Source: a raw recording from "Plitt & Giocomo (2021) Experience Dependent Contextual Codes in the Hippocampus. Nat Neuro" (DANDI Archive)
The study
Head-fixed mice run virtual linear tracks whose appearance blends between two extremes (morph 0 and morph 1) during two-photon imaging of hippocampal CA1. The authors ask how prior experience shapes the representation of position and context.

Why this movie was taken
It is one of many recordings across mice and training groups, not chosen for what it shows. Awake male R3 (CaMKII-cre, rare morph group, trained largely on the extremes) runs for rewards. GCaMP6f in excitatory neurons brightens as calcium rises. Left: fluorescence. Right: rise above each pixel's clip median, divided by local noise; active cells are bright spots, fine speckle is noise. 140 frames, about 0.32 s apart, 0 to 44.95 s; scale not recorded. Lap 9 (morph 1) ends 1.2 s; lap 10 (morph 0) 2.8-17.8 s; lap 11 (morph 1) 19.6-34.7 s; lap 12 (morph 1) from 36.5 s. Rewards: 12.4 s (277 cm), 30.3 s (344 cm). Licking: 5.2-13.8, 22.7-29.3, 30.3-32.0, 42.0-45.0 s. Speed is lowest about 12-14 and 30-32 s. Five raw frames averaged, rigidly aligned, smoothed over neighbouring frames, so fast events are blurred; steadily bright cells do not show at right.

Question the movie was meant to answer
Which cells change in fluorescence, when, and does this relate to track position, track type, running or reward?

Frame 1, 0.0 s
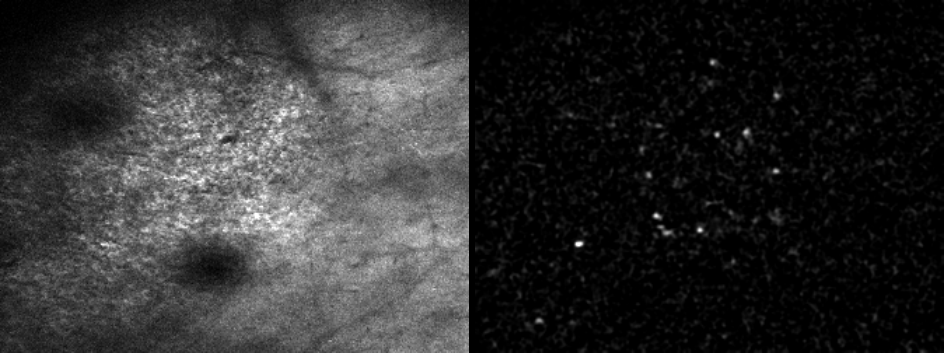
Pyramidal cells of dorsal CA1 are packed into a thin, curved sheet, and this plane cuts it so that the granular central patch is the cell layer. The smoother, streaked tissue beside it is probably neighbouring layer rich in dendrites, axons or alveus fibres, and the dark patches and branching lines are probably blood vessels or their shadows. Pyramidal cells integrate input from CA3 and entorhinal cortex under tight inhibition. When one fires a burst, calcium enters through voltage-gated channels and GCaMP6f brightens, then fades over hundreds of milliseconds, so the signal trails the spikes. In earlier work, many of these cells are place cells, firing at particular track positions and often remapping when the surroundings change. This experiment probes whether the active set follows position, morph, running or reward in a mouse trained largely on the two extremes.

Now the mouse is finishing lap 9 (morph 1), and the population is sparsely active: roughly ten compact, soma-sized spots stand above their own baseline, scattered mostly through the cell layer among many quiet neighbours. They do not form one patch, as expected if neighbouring CA1 cells need not share place fields. They could be end-of-track cells, but one frame cannot separate position from morph, running or chance firing.

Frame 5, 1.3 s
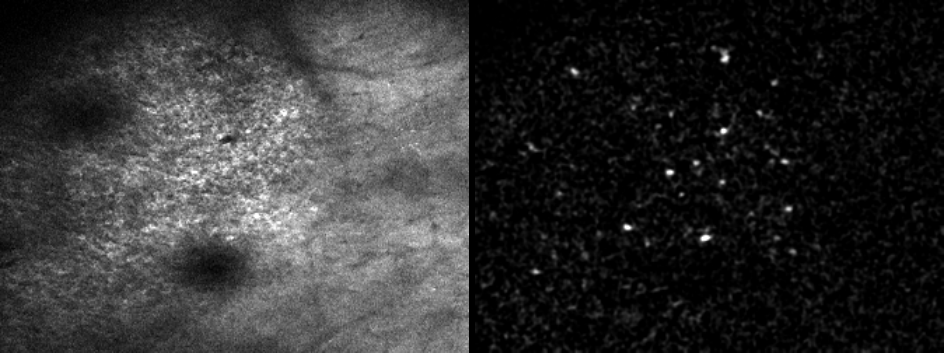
CA1 replaces most of its active set as the mouse runs the last stretch of lap 9 at about 60 cm/s, as expected if place cells hand over one to another along the track. Cells bright at the start, such as the one at the left edge of the active group, fade within about 0.6 s. Others rise and decay in between, and a new group, including one toward the top of the cell layer, is strong by 1.3 s.

In two places, a cell dims while its close neighbour brightens. The other spots do not shift together, so this is probably two cells firing in turn rather than tissue movement. It fits adjacent pyramidal cells having different tuning, although one pass shows only their timing.

Several of the latest cells were already rising at 1.0 s, so they may code the track's end rather than respond to the lap ending at 1.2 s, although averaging across frames blurs onset. Running is fast and steady, and neither licking nor reward occurs, so none of these explains the turnover. Repeated laps must show whether this order is tied to position or morph.

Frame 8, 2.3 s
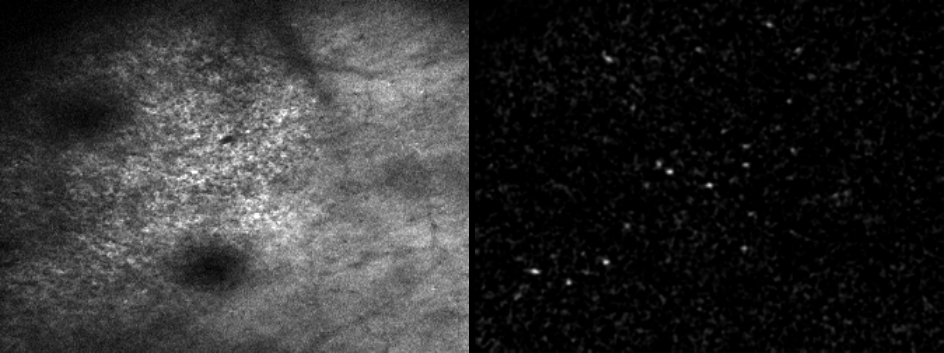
CA1 stays active into the gap between laps, then quietens just before lap 10. Reaching the track's end does not silence the cells at once: the group that was strong at the end of lap 9 fades in a staggered way. The cell above the lower dark patch and the one toward the top of the layer dim by 1.9 s, while a central cell stays bright until then and remains faintly visible at 2.3 s. Slow GCaMP decay could explain some of this persistence.

It does not explain the newcomers. Two cells, one in the upper left of the layer and one toward its lower right, become strong by 1.6 s, and a lower-left cell brightens markedly. Faint new ones, one to the lower right of the central cell and others at lower left, join by 1.9-2.3 s, so the handover continues at a lower level. These may mark the track's end, the transition, distance run or elapsed time; one gap cannot tell.

The mouse still runs at about 60 cm/s, so slowing does not explain the weakening by 2.3 s. Fewer spikes while track cues are changing is one possibility, though the background speckle weakens too, so part of the drop may be imaging. Reward and licking are again absent.

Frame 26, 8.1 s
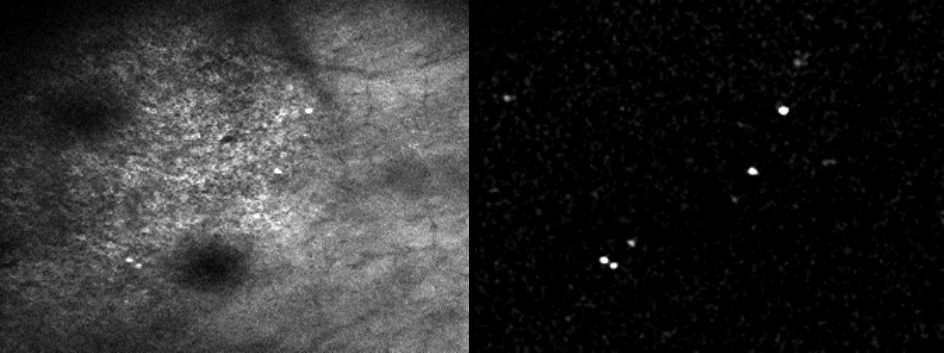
On lap 10 (morph 0), CA1 rebuilds an active set that keeps changing, as expected for place cells taking turns along a track. Activity is still weak at 3.2 s, just after the lap begins, so the return of track cues did not recruit many cells at once. A scattered group is up by 4.2 s and largely different cells by 5.2 s. One near the upper-left dark patch is strong at 4.2 s, dimmer at 5.2 s and strong again at 6.1 s, so it probably fired more than one burst.

Then fewer cells carry the signal as the mouse slows from about 60 to 24 cm/s and so enters fewer fields each second. Left of the lower dark patch, one cell peaks near 7.1-7.4 s; its touching neighbour, weaker at 7.1 s, overtakes it by 8.1 s. Two cells toward the layer's right edge also become strong, bright in raw fluorescence too, probably from intense bursting.

Licking starts at 5.2 s and continues, so licking alone does not explain this turnover; reward has not come. Position and morph remain inseparable until a morph 1 lap.

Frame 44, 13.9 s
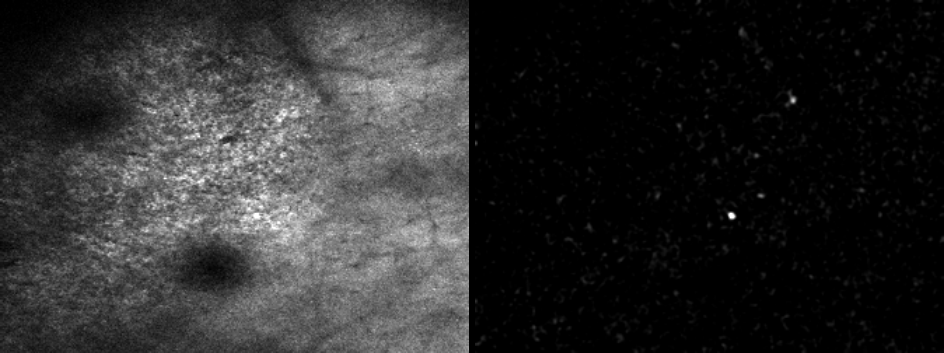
CA1 keeps exchanging active cells while the mouse runs at just over 20 cm/s, then falls nearly quiet around the reward stop. The four strongest cells at 8.1 s have dimmed or nearly vanished by 9.1 s, and different scattered cells lead at 9.1, 10.0 and 11.0 s, consistent with successive place fields on the morph 0 track.

By 12.0 s only a few weak spots remain. This lull sets in before the 12.4 s reward, during licking and while the mouse still covers about 20 cm/s, so neither reward delivery, a lack of licking nor a full stop explains its onset. The stop, about 3 cm/s between 12 and 14 s at 277 cm, probably prolongs it: elsewhere, place-cell rates inside their fields fall from about 13 Hz during running to 4 Hz at rest (PMC13400744), and a stationary animal crosses no new fields. The field also dims slightly, which weakens faint cells.

After reward, one cell in the lower right of the layer is strong at 12.9 s and still strong at 13.9 s, longer than most earlier turns. It may be a place cell still firing while the mouse rests in its field, as CA1 cells can, or a reward-related cell; one stop cannot tell.

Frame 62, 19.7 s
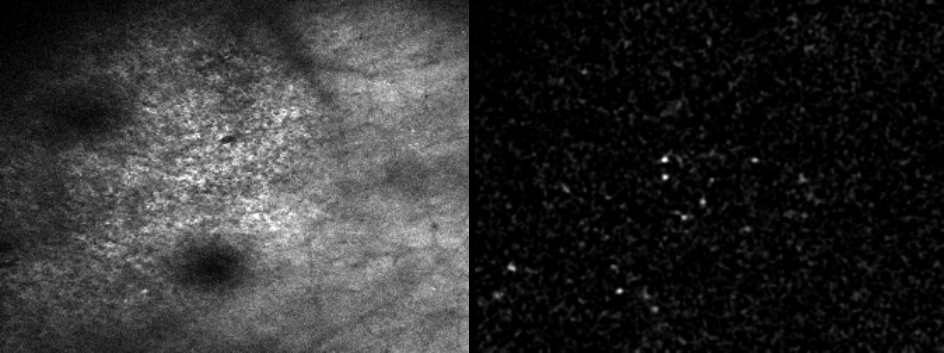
CA1 resumes handing activity from cell to cell as the mouse leaves the reward zone at nearly 50 cm/s, so activity returns with running. The cell that stayed strong after reward is only faint at 14.9 s, as licking has ended and the mouse moves on; reward, licking and place explanations all remain possible. By 15.8 s a larger scattered group is active, and largely different cells lead at 16.8 and 17.8 s, consistent with place fields over the rest of the morph 0 track. Near the layer's right edge, one cell is strong at 14.9 s and a nearby one at 17.8 s, also bright in raw fluorescence.

In the gap, CA1 runs part of the sequence it ran in the previous gap. A central cell leads by 18.4 s, then one to its lower right by 18.8 s, then one right of the lower dark patch by 19.1 s: the same sites, in the same order and at about the same delay after the lap ends. Those gaps followed opposite morphs at similar speed, so this code does not depend on the lap just run; elapsed time, distance and the coming start remain possible. The cells strong at the end of lap 9 are mostly absent from the end of lap 10, as expected if the track's end is coded differently on each morph, though one lap of each cannot show it.

Lap 11 began 0.1 s before the last frame, so activity there cannot yet be credited to morph 1 cues.

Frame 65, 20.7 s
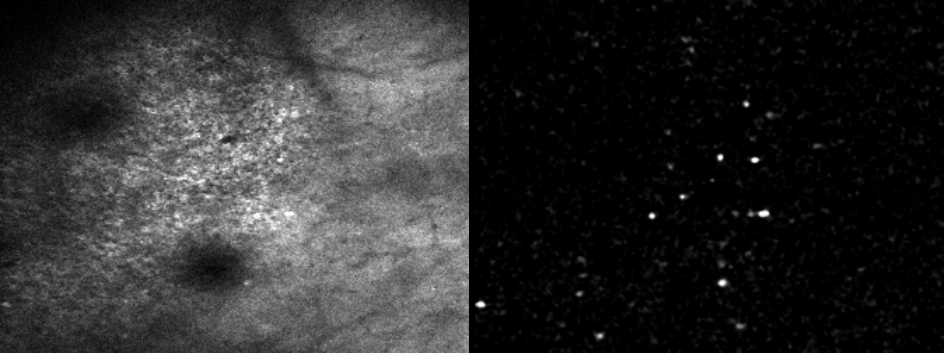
CA1 replaces its gap-period activity with a new active set in the first second of lap 11 (morph 1). The two central cells that were bright at 19.7 s fade one after the other, by 20.0 and 20.4 s, while the cell to their right, faint at 19.7 s, is strong by 20.0 s and stays so. Others join later, including one near the layer's right edge and one at the far left of the field, both also bright in raw fluorescence. Just right of the lower dark patch, one cell rises first and dims as its neighbour strengthens, consistent with successive firing.

These cells strengthen while background speckle weakens, so fluctuating noise does not explain them. Neither licking nor reward occurs, leaving start position, returning cues or running as candidates. Lap 10 was still weak 0.4 s after starting, with only a few of these sites faintly lit, whereas several cells are already strong at that point here. The mouse entered both laps at about 60 cm/s, so speed is a poor explanation; morph or lap-to-lap variability could contribute.

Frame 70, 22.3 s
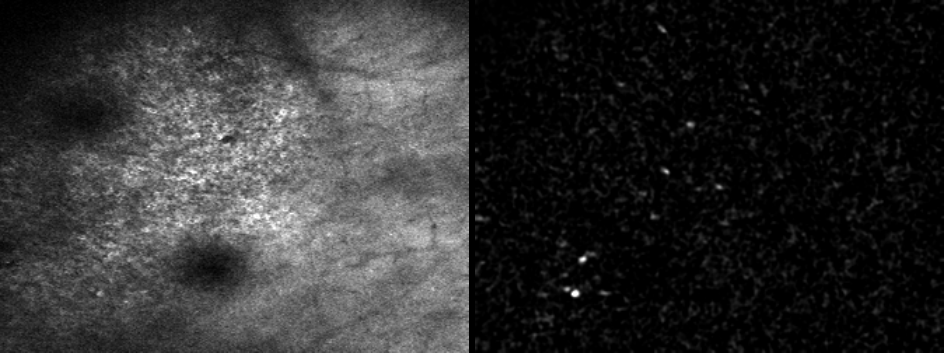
CA1 hands activity from its early-lap group to a smaller set as lap 11 (morph 1) continues. Two of the central cells strong at 20.7 s dim sharply by 21.0 s, while the group near the layer's right edge and the far-left cell fade more slowly, until about 21.7 s. Differences in burst length, place-field width or calcium load could explain these staggered declines. The right-edge spots fade together, so they may be coactive neighbours or one cell with part of its process.

A cell toward the top of the layer is bright from 21.0 to 21.7 s, then almost gone by 22.0 s. Left of the lower dark patch, two cells brighten together by 21.3 s; one dims by 22.0 s, the other persists, and a third nearby becomes strongest at 22.3 s.

Licking has not begun and no reward has come, so neither drives this handover; successive place fields fit. The sparser activity precedes the lowest-speed period, so marked slowing for reward is not needed for a lull, though stronger speckle may hide weak cells.

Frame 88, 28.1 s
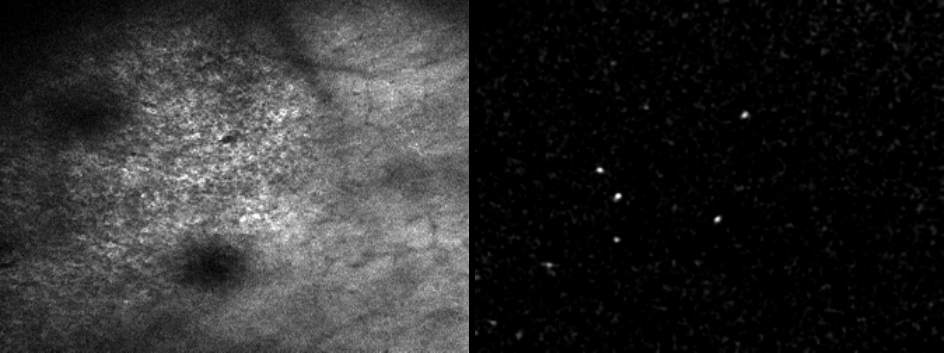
CA1 keeps passing activity between small groups as the mouse probably searches for reward on lap 11, as expected for a place-cell sequence. By 23.3 s a far-left cell and one at the layer's right edge are strong, the latter also bright in raw fluorescence, probably from bursting. The far-left cell sits at the site that lit briefly at 6.1 s on lap 10; the mouse was near 135-140 cm then and 155-175 cm now, so this may be one place field kept on both morphs. A close neighbour then replaces it, staying bright through 25.2 s and almost gone by 26.2 s. The strongest lower-left cell outlasts two briefer neighbours, fading only after 24.3 s, so adjacent cells again differ in timing and duration.

Few cells are clear at 25.2 s although background speckle is weak, so this sparseness is probably real. A different set appears at 26.2 s; by 27.2 s most have faded, and two central-left cells become visible, strengthening by 28.1 s.

Licking starts at 22.7 s and could contribute to the 23.3 s cells, but it continues while they fade and others take over. Reward has not come, so this turnover fits position better than licking alone.

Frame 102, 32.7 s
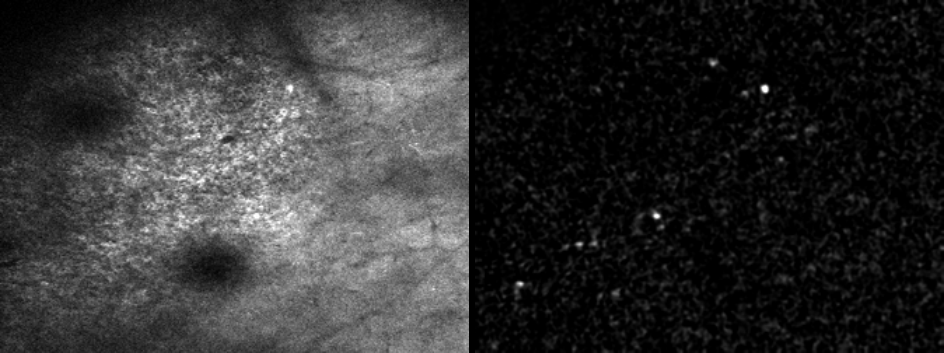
CA1 hands activity on as the mouse approaches reward, falls nearly silent while it is slow, then recruits cells again. The central-left cells fade by 29.8 s. Toward the layer's lower right, one cell dims as its touching neighbour takes over; the neighbour stays strong at 30.4 s but is gone by 31.0 s.

This repeats the lap 10 lull at another position and on the other morph, favouring slowing as a main cause. Licking continues through it, and on lap 10 the lull began before reward. The silence is again broken by a lone cell: one at lower left is bright from 31.4 to 32.3 s while the mouse sits near 343 cm. The lower-right cell of the first stop is not active, so neither behaves as a general reward cell; each may signal the place of its stop, though position and morph both differ.

A cell at the layer's upper-right edge is strong at 29.8 s, before reward, nearly lost at 31.0 s, and strong again by 32.7 s, also in raw fluorescence. It may have a place field here, with firing reduced during slowing; both peaks fall outside licking. Other cells join by 32.7 s, although speckle is stronger.

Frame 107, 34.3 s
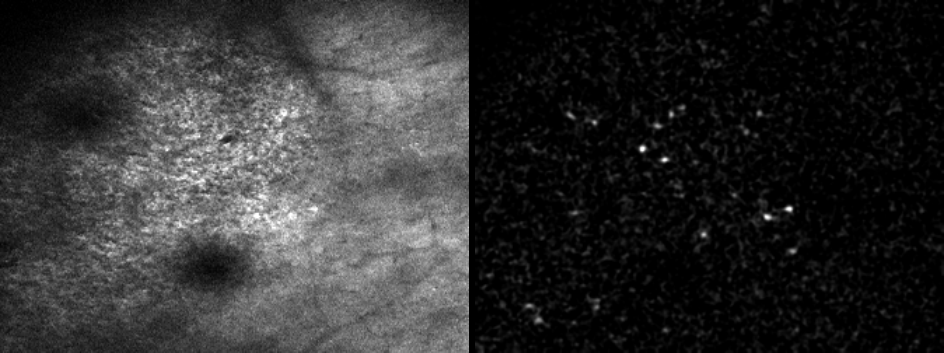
CA1 is back to rapid handover as the mouse covers the last stretch of lap 11 at 50-65 cm/s, much as it was after the lap 10 reward, which again ties recovery from the lull to renewed running. At the upper-right edge the signal passes to a touching cell just above the first and stays strong until 33.3 s, while a cell toward the top of the layer rises to join it; both drop by 33.6 s. The cells nearer the lower dark patch and at lower left fade slightly earlier.

The top cell and these two occupy sites that were bright at 0.0 s, late on lap 9, also morph 1. The mouse was near 400 cm then and about 370-395 cm here, so they are probably place cells firing again near the same part of the track.

A central cell, not evident at 33.0 s, becomes strong by 33.3 s and dominates through 34.0 s, probably from sustained bursting. A close neighbour joins it as it begins to dim. By 34.3 s two cells at the layer's lower-right edge lead, also bright in raw fluorescence, amid several weaker ones. Licking has stopped and reward is past, so neither drives each handover; successive place fields near the track's end fit better.

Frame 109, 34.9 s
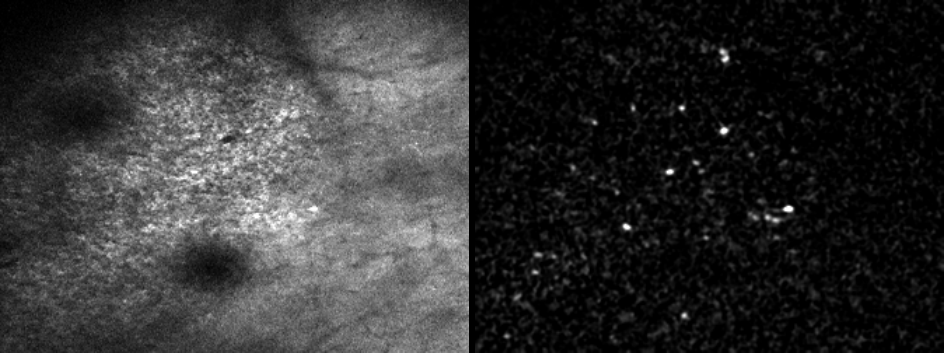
CA1 swaps most of its active set again as the mouse crosses the end of lap 11, while one cell carries through. Two central cells fade by 34.6 s, and a close neighbour of one, faint then, is strong by 34.9 s; the right-edge cell holds its place, so this is probably a handover rather than tissue movement. That right-edge cell brightens further and stays strong, also in raw fluorescence, suggesting sustained bursting, whereas its companion drops by 34.9 s.

Cells in the upper right of the layer and above-left of the lower dark patch also rise to strong signals. A pair toward the layer's top appears by 34.6 s, before the lap ends at 34.7 s, although frame averaging blurs onset. This is the end of lap 9 over again: the right-edge, central, upper-right and above-left cells lit the same sites in the same order around 1.2 s, at about the same time relative to the lap's end. The end of lap 10 (morph 0), run at similar speed, did not recruit this set. Without licking or reward here, a place code for the end of the morph 1 track fits best, though distance from reward also differed between laps 10 and 11.

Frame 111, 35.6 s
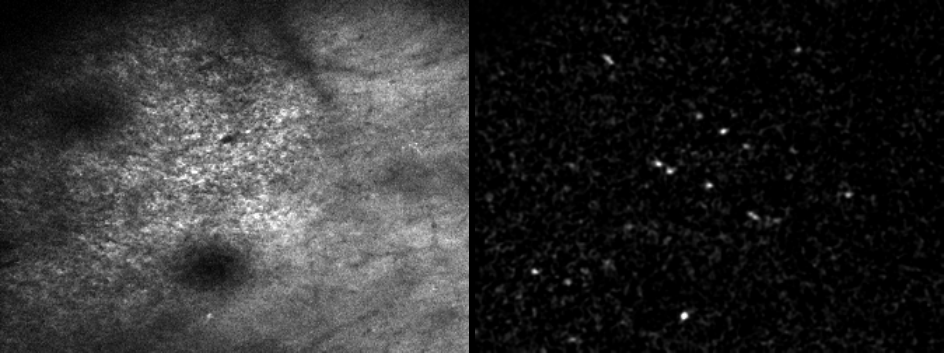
CA1 again carries activity into the gap between laps while its end-of-track set dies away in stages. The right-edge cell, strongest at 34.6-34.9 s, drops by 35.2 s as the top pair fades; the cell above-left of the lower dark patch is still bright then and dims by 35.6 s. The upper-right and central cells also hold until 35.2 s and fade more slowly, so GCaMP decay from one shared stop in firing is unlikely.

Newcomers arrive as these fade. A touching neighbour of the central cell appears by 35.6 s, as does another cell just below and to its right. Below the lower dark patch, a spot moderate at 34.9 s becomes strong by 35.2 s and stays so, also in raw fluorescence; outside the dense layer, it may be a displaced cell or a process.

The order is that of the gap after lap 9, also morph 1: the top and above-left cells fade before the central one, at the same sites, and the cell to its lower right follows. The central and lower-right pair also fired in turn in the gap after lap 10 (morph 0), so the start of the sequence seems tied to the lap just run and its later part shared. Licking and reward are absent and all three gaps were run at about 60 cm/s, leaving the transition, distance or elapsed time.

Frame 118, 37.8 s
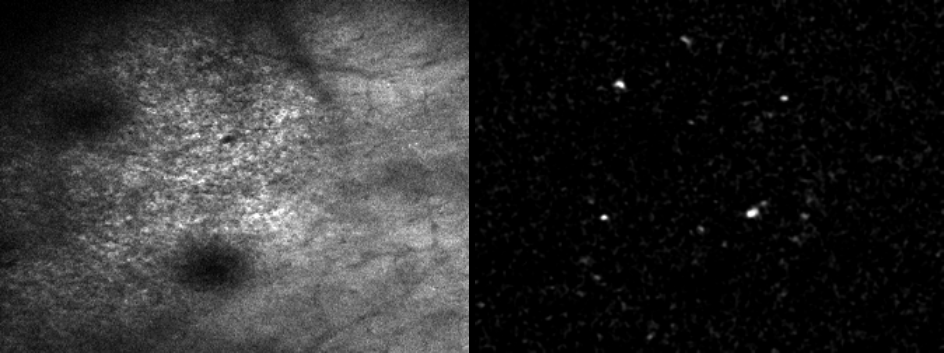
CA1 runs through another gap sequence, then starts lap 12 (morph 1) sparsely before a new set takes over. The spot below the lower dark patch and one of the touching central cells drop sharply by 35.9 s, while a cell higher in the centre surges. It is strongest at 36.2-36.5 s, also bright in raw fluorescence, so it probably burst strongly before the lap began at 36.5 s. It is still bright at 36.9 s, weak by 37.2 s and gone by 37.5 s; slow GCaMP decay may explain part of that persistence.

Several weaker cells visible at 36.9 s fade too. A top-of-layer cell briefly leads at 37.5 s, then scattered cells, including a strong lower-right one, take over by 37.8 s as speckle weakens.

Some of the 36.9 s cells are those that led the start of lap 11 at 20.0-20.4 s, weaker here, so morph 1 starts share cells but not their strength. The top cell is the one lit at 3.6-4.2 s on lap 10, morph 0; the mouse was near 50-60 cm both times, so its field seems to ignore morph. Licking and reward are absent.

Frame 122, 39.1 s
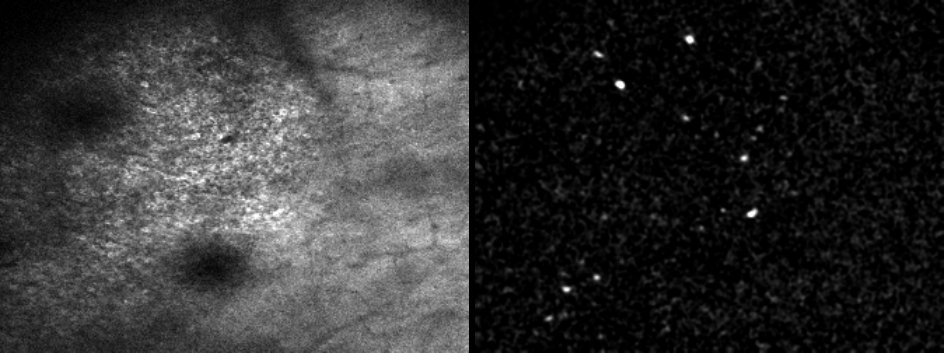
CA1 adds new cells around a core that keeps firing as lap 12 (morph 1) proceeds, so the early-lap set is only partly replaced. Two cells, one in the upper left of the layer and the strong lower-right one, stay bright throughout. This probably reflects repeated bursts across broad place fields, since one burst followed by GCaMP decay should fade over 1.3 s.

Between them others take shorter turns. A cell just above the lower dark patch jumps up by 38.2 s and is nearly gone by 39.1 s; a central cell peaks at 38.5-38.8 s, then dims. The left-hand and upper-right cells fade as a lower-left group builds from 38.5 s. At the top of the layer, a strong cell appears by 39.1 s, slightly offset from the one fading at 37.8 s, so it is probably a neighbour.

One of the lower-left group lit the same site on lap 11 at 21.3-21.7 s, with the mouse near 90-120 cm on both laps, as a morph 1 place field would. The top cell of lap 11 was a different one, so the two passes share only part of their sequence. Licking and reward are absent, so position or running fits better.

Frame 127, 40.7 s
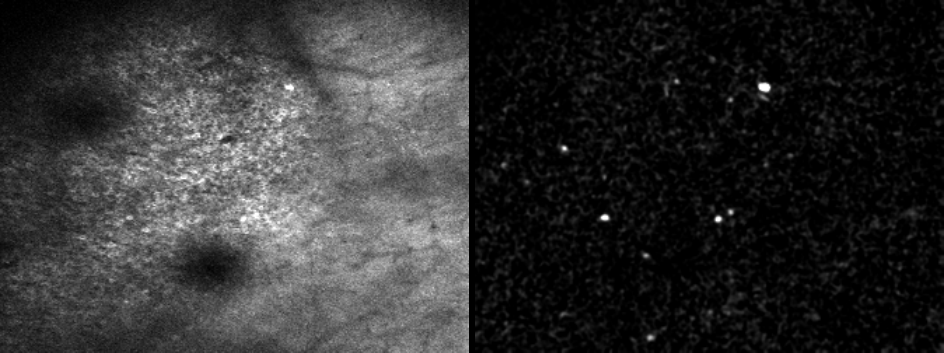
CA1 now retires the core that had been firing since early lap 12 and recruits a different set. The top, upper-left and lower-right cells, still bright at 39.5 s, dim by 39.8 s and are nearly lost by 40.1 s. At the lower right, a touching neighbour takes over by 39.8 s, followed by two others nearby, the last strengthening only at 40.7 s. Cells elsewhere hold their place, so this looks like clustered cells firing in turn, although some spots could be processes.

A far-left cell peaks at 39.8-40.1 s and fades as one at the layer's upper-right edge jumps from faint to very strong by 40.4 s, also in raw fluorescence, probably from intense bursting.

The far-left cell is the one lit at 23.0-23.9 s on lap 11 and, briefly, at 6.1 s on lap 10. The mouse was near 135-140 cm on lap 10, 155-175 cm on lap 11 and 150-165 cm here, so one place field shared by both morphs fits. Licking had begun on laps 10 and 11 but not here, so it is not required. The right-edge cell of 23.3 s was a different one, farther out. The edge cell here fits the upper of the two touching cells seen there on lap 11, and the site lit at 5.5-6.8 s on lap 10.

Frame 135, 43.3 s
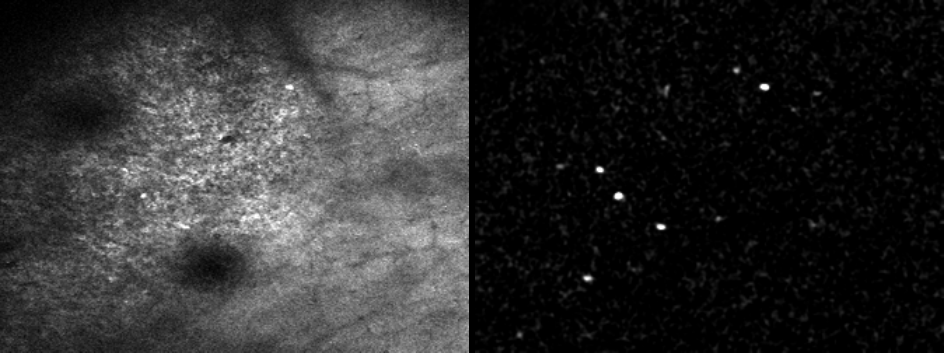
CA1 is building a new left-side group on lap 12 while one cell keeps firing through the handover. The upper-right edge cell stays strong for nearly 3 s, too long for one burst and GCaMP decay, so it probably bursts repeatedly across a broad field. The lower-right cell peaks at 41.1-41.4 s and declines until weak by 43.0 s. A spot in the streaked tissue beyond the layer is bright from 41.7 to 42.7 s, and could be a displaced cell or a process.

A cell beside the upper-left dark patch lights at 41.4-41.7 s. A left-central cell then appears faintly at 42.0 s and is strong by 42.4 s. A lower-left cell is strong by 43.0 s, and two more strengthen by 43.3 s.

The cell beside the dark patch, then the left-central cell and one of the two later ones, fired at the same sites late in lap 11's search, again with the dark-patch cell about 1 s ahead. They peak at nearby positions, about 245, 300 and 280 cm then against 220, 255 and 265-275 cm here, so a morph 1 place sequence, loosely repeated, fits. Licking begins at 42.0 s, after the first of them, whereas on lap 11 it preceded all three by 3.5-6 s, so licking onset does not set their timing.

